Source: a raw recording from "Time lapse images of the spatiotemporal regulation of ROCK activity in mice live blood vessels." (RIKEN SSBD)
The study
Subcutaneous arterioles of living mice were imaged by two-photon microscopy before and after focal laser ablation, used as a model of vasospasm. Mice expressed FRET sensors for ROCK, ERK or PKA, or a calcium sensor in smooth muscle; some received fasudil, hexamethonium, atropine or PBS.

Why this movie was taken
It is one of several ROCK-sensor recordings in the hexamethonium (ganglionic nicotinic blocker) group, for comparison with control, atropine and fasudil recordings. The drug was presumably given beforehand; dose unknown. Top: total sensor fluorescence (structure). Bottom: FRET/CFP ratio relative to baseline, blue 0.8, green 1.05, red 1.3 (higher = more ROCK activity); dim where signal is weak, grey where saturated. The sensor is in many cell types, and the ratio is uncalibrated and unreliable in burned tissue and flowing blood. One optical plane, smoothed, no motion or focus correction; field 145 x 36 µm. 44 frames, 5.01 s apart, 0-216 s: frames 1-10 baseline, 11-19 black (no images), imaging resumes at frame 20 (95 s). Ablation, inferred to fall in the pause and possibly more than one shot, was not filmed; saved target 49% across, 38% down.

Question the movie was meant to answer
With hexamethonium, do the vessel's shape and ROCK sensor ratio differ before and after ablation, and if so where and for how long?

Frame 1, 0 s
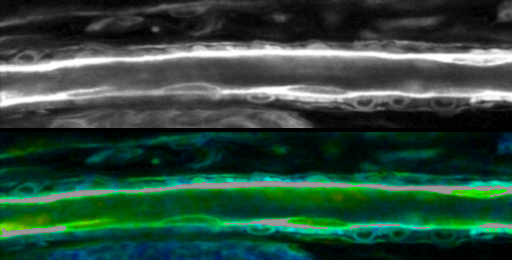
This is a subcutaneous arteriole cut lengthwise, its open lumen, roughly 10 µm wide, running between two nearly parallel walls. Endothelial cells line the lumen; the pale ovals bulging inward from the lower wall are probably their nuclei. Smooth muscle cells wrap around the tube, so the plane cuts them crosswise: the small profiles outside the bright lining, some ring-like around a dark centre that is probably a nucleus, fit this. The saturated line between the layers may include autofluorescent internal elastic lamina, and no ROCK value can be read from it.

In smooth muscle, calcium activates myosin light-chain kinase and drives contraction, while RhoA-activated ROCK inhibits myosin phosphatase and so sustains tone. Sympathetic nerves normally add constrictor drive; hexamethonium should cut it off at the ganglia, leaving local responses of muscle and endothelium. The coming injury, aimed near the middle of the upper wall, tests whether constriction and ROCK activation survive without that relay.

For now the vessel is intact, with no focal narrowing. The sensor ratio is near or below the middle of the scale in the muscle and near the middle in unsaturated parts of the lining, with no hotspot at the target. Because the ratio is uncalibrated, that difference need not mean less ROCK activity in muscle.

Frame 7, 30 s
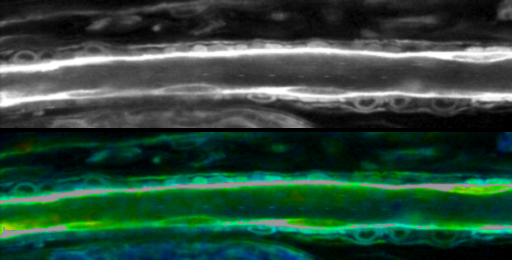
The arteriole holds a steady resting diameter: its walls shift by a small amount from frame to frame, but no segment narrows progressively and no contraction spreads along it. With hexamethonium presumably blocking ganglionic drive, any remaining tone would rest on the muscle's own activity, wall pressure and endothelial signals, but a stable width cannot show how much tone there is.

Smooth muscle profiles outside the lining go in and out of view, most clearly a ring-like one on the upper wall, and a patch of the lower lining saturates only at 20 s. Pulse or breathing probably moves the vessel through the optical plane, so these are not cell responses.

Blood is probably still flowing: brief streaks appear in the lumen, and at 30 s a row of spaced dashes fits labelled blood cells, or one cell caught repeatedly during scanning.

The ROCK sensor ratio only flickers in muscle and lining, with no lasting rise at the target, so the pre-injury baseline is stable.

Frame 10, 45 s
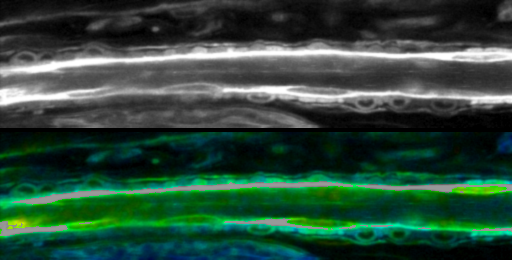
The arteriole reaches the end of its baseline, the last image before the pause, without constricting. Both walls keep their spacing along most of the vessel, so the muscle is holding its length, whatever its tone under hexamethonium.

The one apparent exception is the far left end, away from the target, where bright lining spreads into the lumen, most at 40 s and partly receding by 45 s. The outer edges there do not visibly close in, and by 45 s part of the upper lining has dropped out of saturation, so the plane is probably grazing the curved lining rather than a cell swelling or contracting. The high ratio beside that patch was already there at 30 s and borders saturated pixels, so it is weak evidence for ROCK activation.

Muscle around the target shows no sustained rise in ROCK ratio. Fine lengthwise streaks in the lumen at 45 s fit continuing blood flow, though not its speed. Later changes can be judged against this open vessel, allowing for focus drift at its left end.

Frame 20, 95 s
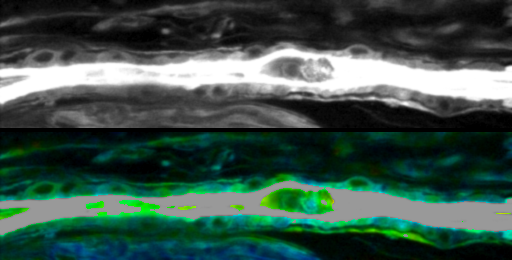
The arteriole constricted during the unfilmed interval, along nearly the whole field and not only at the injury. Its bright linings now meet or almost meet, leaving slits and one pocket. Smooth muscle on both sides forms a thicker layer with rounder dark nuclei, while the outer borders have moved in less; that is how muscle shortening around the tube thickens the wall inward, so a plane shift alone is unlikely. Narrowing is least clear at the far left.

With hexamethonium presumably active, this suggests that constriction does not need ganglionic relay. Calcium entry into injured muscle, released mediators or directly excited nerve endings could drive it.

The pocket, just beyond the target, holds smooth and granular rounded bodies, perhaps trapped blood cells, platelets or injured endothelium.

ROCK activity in the lining is unreadable through saturation, and measurable muscle shows only slight, patchy ratio increases. The clearest high ratio is a strip outside the lower muscle, possibly perivascular cells or injury autofluorescence.

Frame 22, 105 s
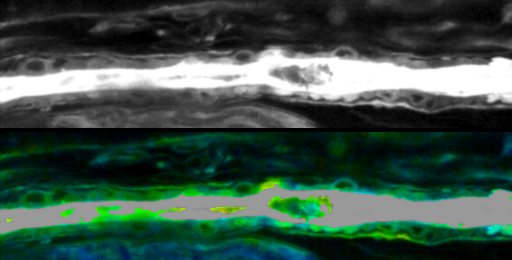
The arteriole stays constricted ten seconds after imaging resumes, and the pocket beside the target is being squeezed further. Its bulge in the upper wall flattens, and the smooth rounded body loses its clear outline by 100 s while the granular one remains, so these contents are probably lodged, although the plane also shifts along the vessel. The far-left wedge of lumen has also largely closed. Below and beyond the pocket, muscle cells now bulge outward as a scalloped row, as expected of shortened cells, with part of the change due to the new plane.

The main ROCK candidate is a spot in the upper wall over the pocket, near the target. A ring-like profile, probably a muscle cell, appears there at 100 s; by 105 s the spot is brighter, partly saturated and higher in ratio. Local ROCK activation could do this, but so could burn autofluorescence or lining entering the plane. Muscle farther left also shifts slightly upward in ratio on both walls, which fits ROCK sustaining contraction but needs to persist.

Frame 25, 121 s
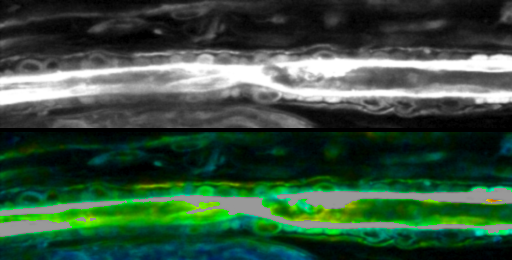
The arteriole begins to reopen on either side of the injury, while a short segment at the target stays pinched shut. Slits widen first on the left, by 116 s; the right side opens mostly in the next five seconds, to a lumen of about 6 µm, showing a small rounded body, possibly a blood cell. Relaxing muscle, or blood pressure refilling the tube and unfolding the lining, could do this. The lower-right muscle profiles flatten as it opens, which fits the second. The right lining's outer diameter grows from about 7 to 10 µm as its wall thins; a ring of constant cross-section would open its lumen by about that much, so the reopening need not be a plane effect.

At the pinch, the lower lining bends inward above a rounded muscle profile, and the pocket shrinks to a granular wedge. Local contraction, injured lining or a plug could each hold it closed.

The bright spot above the pocket fades by 116 s, but the sensor ratio is now raised along the upper muscle layer, about 0.07 above baseline near the target and along the left segment, and only about 0.03 on the far right. It has climbed while the vessel begins to relax, so ROCK may be rising behind the contraction, or injury may be shifting the ratio. A thin line outside the upper muscle left of the target, probably perivascular tissue, rises too. Ratios within the lumen cannot be read as ROCK activity.

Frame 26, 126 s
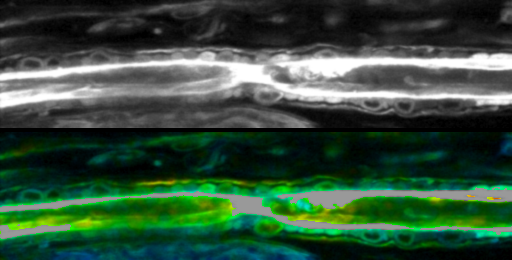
The arteriole keeps reopening, and its remaining closure is now a plug-like pinch only about 10 µm long, centred on the target. On the left, the lumen widens into a clear channel that ends bluntly against the pinch, as the fold of lining that crossed it drops toward the lower wall. There the two linings move about 3 µm farther apart in five seconds and their outer edges spread by about 2 µm, so the tube itself is dilating as muscle eases, besides having a buckled lining smoothed by blood pressure.

The right side changes less. A small curved body lies almost where the rounded one lay at 121 s; if it is the same blood cell, blood there is nearly stagnant or the cell is stuck, as a blocked vessel would predict.

The rounded muscle profile under the pinch has a raised ratio in both frames, highest in its dim centre, where little sensor makes the ratio unreliable; its rim is close to the muscle beside it. The upper muscle stays raised as well, about 0.09 above baseline near the target and 0.08 along the left segment. This could be ROCK-sustained tone that fades more slowly than the closure, but an effect of injury on the ratio is equally possible.

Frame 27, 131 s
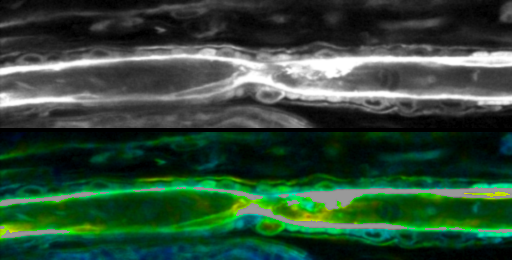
The arteriole refills up to the injury, so the closure is now a narrow neck between two open channels. On the left, the fold of lining settles almost flat against the lower wall and the lumen returns to roughly its resting width or slightly beyond it. The upper lining bows outward and thins enough to lose some saturation, which fits easing muscle and blood pressure stretching a slack lining.

At the neck, the bright plug resolves into upper and lower linings converging at a point, with a thin strand of lining still lifted from the lower wall beside it. The granular mass beyond stays attached to the upper wall, possibly platelets or damaged endothelium. Whether blood passes is unclear: the curved body on the right is no longer recognisable and other shapes have appeared, which weakens the idea that it was stuck.

The rounded muscle profile under the neck keeps its raised ratio, most clearly in its dim centre. Muscle above the reopened left lumen also remains above its baseline ratio although the vessel there is open, so a raised ratio is not by itself a sign of closure. High ratios at the neck border saturation and are unreliable.

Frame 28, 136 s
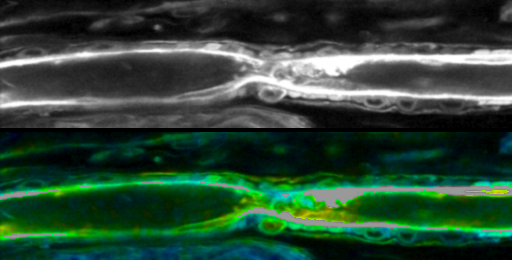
The arteriole distends further on the left of the injury while the neck at the target barely begins to part. The upper wall shifts outward and the lower one the other way, so the walls there stand about 14 µm apart against 10 µm at rest. The tissue beneath the vessel is pushed outward as well, which argues for real dilation. Earlier reopening smoothed the lining and widened the tube; here the upper muscle layer moves too, and its ring-like profile flattens, as expected when relaxed muscle is stretched by blood pressure. The right channel barely widens. Blood pushing from the left against a blocked neck could explain this imbalance, but flow direction is unknown and the plane may contribute.

At the neck, the lower lining arches unbroken over the rounded muscle profile, whereas the upper lining frays into small rounded bodies near the target. The two linings are now about 5 µm apart, but those bodies bridge the gap, so passage of blood is not shown. They could be blebs of injured endothelium or platelets.

The muscle profile keeps its raised ratio, and so does the upper muscle near the target and along the distended segment, at about 0.07 to 0.09 above baseline. Muscle that is being stretched is thus not showing a falling ROCK ratio, so the ratio does not simply track contraction here.

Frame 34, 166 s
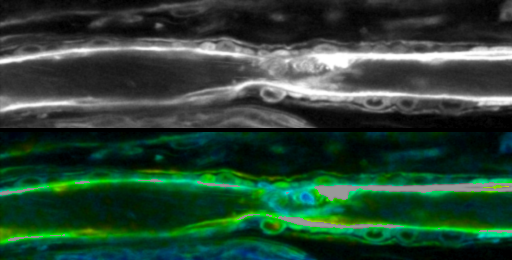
The arteriole appears to regain flow through the injured neck. Until 151 s the left channel, which widens further to about 16 µm, holds separate, curved blood-cell-like bodies, which suggests slow or stalled blood; from 156 s they become long, fine streaks, as expected when cells cross the scan quickly. Streaks also appear beyond the neck at 156 and 161 s, so blood is probably passing.

The neck widens to about 6 to 7 µm between its linings, each shifting outward by about a micrometre or less, while the lower lining stays arched over the rounded muscle profile. A spike on the lower lining stretches into streaks around 156 s, and by 166 s a hazy plume trails obliquely across the neck, perhaps platelets or torn endothelium sheared by flow. Under the upper wall, rounded bodies now form a larger whorled mass, probably a partial plug.

That mass has a low ratio, which need not mean low ROCK activity in possibly damaged or newly arrived cells. Opposite it, a mostly unsaturated lens-shaped body on the lower lining, probably an endothelial cell, has a raised ratio until 161 s, about 1.15 against 1.04 to 1.07 for the oval there at baseline; it dips to about 1.09 as the plume spreads beside it at 166 s. Local endothelial ROCK activation is possible, but so are injury and signal from neighbouring material. Upper muscle near the target stays 0.08 to 0.1 above baseline.

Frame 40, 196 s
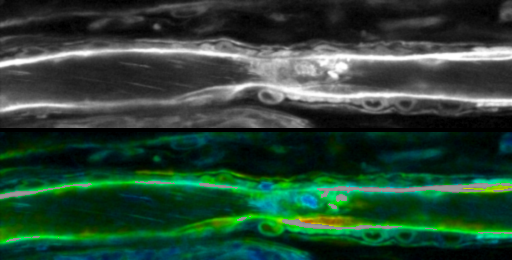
The arteriole's walls stay relaxed while a plug grows in the injured neck. From 171 s, granular material extends from the upper wall toward the lower lining and spans most of the lumen in this plane. That timing fits platelets collecting on damaged endothelium, though swollen cell debris could look similar. Its bright far end separates into rounded bodies by 191 s, perhaps loosening aggregates or dying cells.

Blood still moves on the left, but unsteadily: long streaks at 171 and 196 s alternate with shorter bodies at 176 and 186 s. Fine streaks beyond the neck at 181 and 186 s suggest that some passes around the plug.

The rounded muscle profile keeps its shape under the arched lining, and its rim holds a steady ratio, still about 0.08 above its baseline and close to its neighbours'. The upper muscle near the target is likewise steady at 0.08 to 0.09 above baseline, so the raised signal outlasts the closure. The lens-shaped body opposite the plug rises again, from about 1.1 at 171-176 s to 1.17-1.19 from 181 s. Most of it is unsaturated, so spillover alone is an unlikely cause; endothelial ROCK activation, perhaps by thrombin or other products of the plug, is plausible but unproven. A small low-ratio cell near the target in the upper wall may be burned.

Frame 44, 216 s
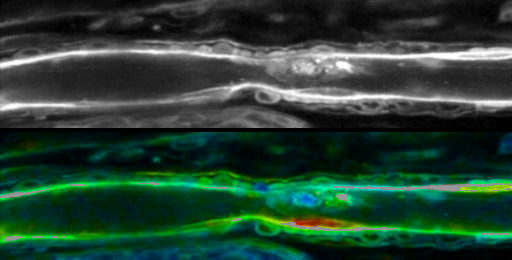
The plug still bridges most of the injured neck at 206 and 211 s, and only in the last image, at 216 s, does a clear channel open along the lower lining. Its hazy skirt is then gone and a rounded granular mass remains under the upper wall. Flow shearing off loose material or compaction could explain this, but muscle profiles farther along the lower wall change shape in the same image, so a plane shift probably contributes. Streaks beyond the plug at 201 and 211 s, then rows of short dashes at 216 s, fit blood passing. The neck's linings stand about 7 µm apart, against about 12 µm at rest.

Opposite the plug, the lens-shaped body, probably an endothelial cell, is sharply outlined by 211 s and reaches a ratio of about 1.23 at 216 s. Its ratio rises while saturation beside it shrinks, which argues against spillover. In cultured endothelium, thrombin raises active RhoA and phosphorylation at a ROCK site (PMC10717653), so local endothelial ROCK activation is plausible, although swelling, movement or injury could also raise the ratio.

The muscle profile under the neck is close to its neighbours, which are themselves still above baseline. Constriction thus largely reversed while the ratio stayed raised by roughly 0.06 to 0.09 in upper muscle near the injury and along the left segment, and by only 0.01 to 0.02 on the far right. Whether that is ROCK activity or an effect of injury, and whether hexamethonium shaped it, needs the control recordings.

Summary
Smooth muscle around this arteriole sets its width. Calcium starts contraction, and ROCK sustains it by restraining myosin phosphatase (PMC12650322). At baseline (0-45 s) the vessel stayed open, about 10 µm wide. When imaging resumed at 95 s, its linings met or nearly met along most of the field and the muscle layer was thicker, so constriction had spread well beyond the target. Because hexamethonium should block ganglionic relay, calcium entry into injured muscle, released mediators or directly excited nerve endings probably drove it.

The vessel reopened on both sides from about 116 s, probably as muscle eased and blood pressure unfolded the lining. By 126 s, closure was limited to a neck at the target, about 10 µm long. The left segment then overshot its resting width. Lengthening streaks on both sides of the neck from 156 s suggest flow returned past it. Granular material, possibly platelets or damaged endothelium, spread across the neck from 171 s and still bridged it at 211 s; only the last image, at 216 s, shows a clear channel along the lower lining, and a plane shift may contribute.

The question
The movie answers partly. Shape clearly differs before and after ablation: closure is nearly vessel-wide at 95-116 s, limited to the target by 126-131 s, and a partial narrowing remains at 216 s, with linings about 7 µm apart against 12 µm. On the right the lining thickened as it closed and thinned as it opened, about as a ring of constant cross-section would, so the closure is probably real.

The ROCK sensor ratio also differs. In upper muscle near the target and along the left segment it was near baseline at 95 s, rose to about 0.08-0.09 above it by 126 s, and stayed roughly 0.06-0.09 above to the end; the far right gained only 0.01-0.02 at the end. The rise therefore built up as the vessel reopened and outlasted closure. It is not proof of ROCK activity: sensor shifts of similar size occurred near the injury in one fasudil recording. Saturation hides most of the lining at peak constriction, and the onset was not filmed.

Two control and two other hexamethonium recordings also show closure along most of the field when imaging resumes, and one control shows a lasting local muscle rise. The fasudil vessel narrowed to about half its width and largely reopened within ten seconds. So few vessels cannot measure a hexamethonium effect, but ganglionic block did not visibly abolish the constriction.

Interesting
First, a lens-shaped, probably endothelial, cell opposite the plug, lying where an oval sat at 0 s, had a ratio of 1.04-1.07 at baseline, about 1.15 at 131-161 s, lower values at 166-176 s, and 1.23 at 216 s. Thrombin or disturbed flow might activate ROCK there. Confidence is moderate for its identity, low for activation, because an oval perivascular body also rose strongly in the fasudil vessel. An endothelial-only sensor, a phosphorylation-dead sensor and thrombin inhibition would test this.

Second, the left segment widened to about 16 µm by 146-151 s and ended near 15 µm, against 10 µm at rest, while the right only regained its resting width. This could be dilation after blocked flow, or pressure stretching relaxed muscle; its persistence after flow returned does not exclude back-pressure, since the neck stayed narrow. Confidence is high for the widening, low for its cause. Volume imaging with flow measurement and nitric oxide synthase blockade would help.

Third, the muscle profile under the neck was flattened at 0 s but remains round at 216 s, with a ratio still about 0.08 above its own baseline, close to its neighbours'. It may be locked in contraction by calcium, ROCK or injury, or merely lie under a buckled lining. Confidence is low. Calcium imaging, a membrane-damage dye and fasudil could distinguish these.

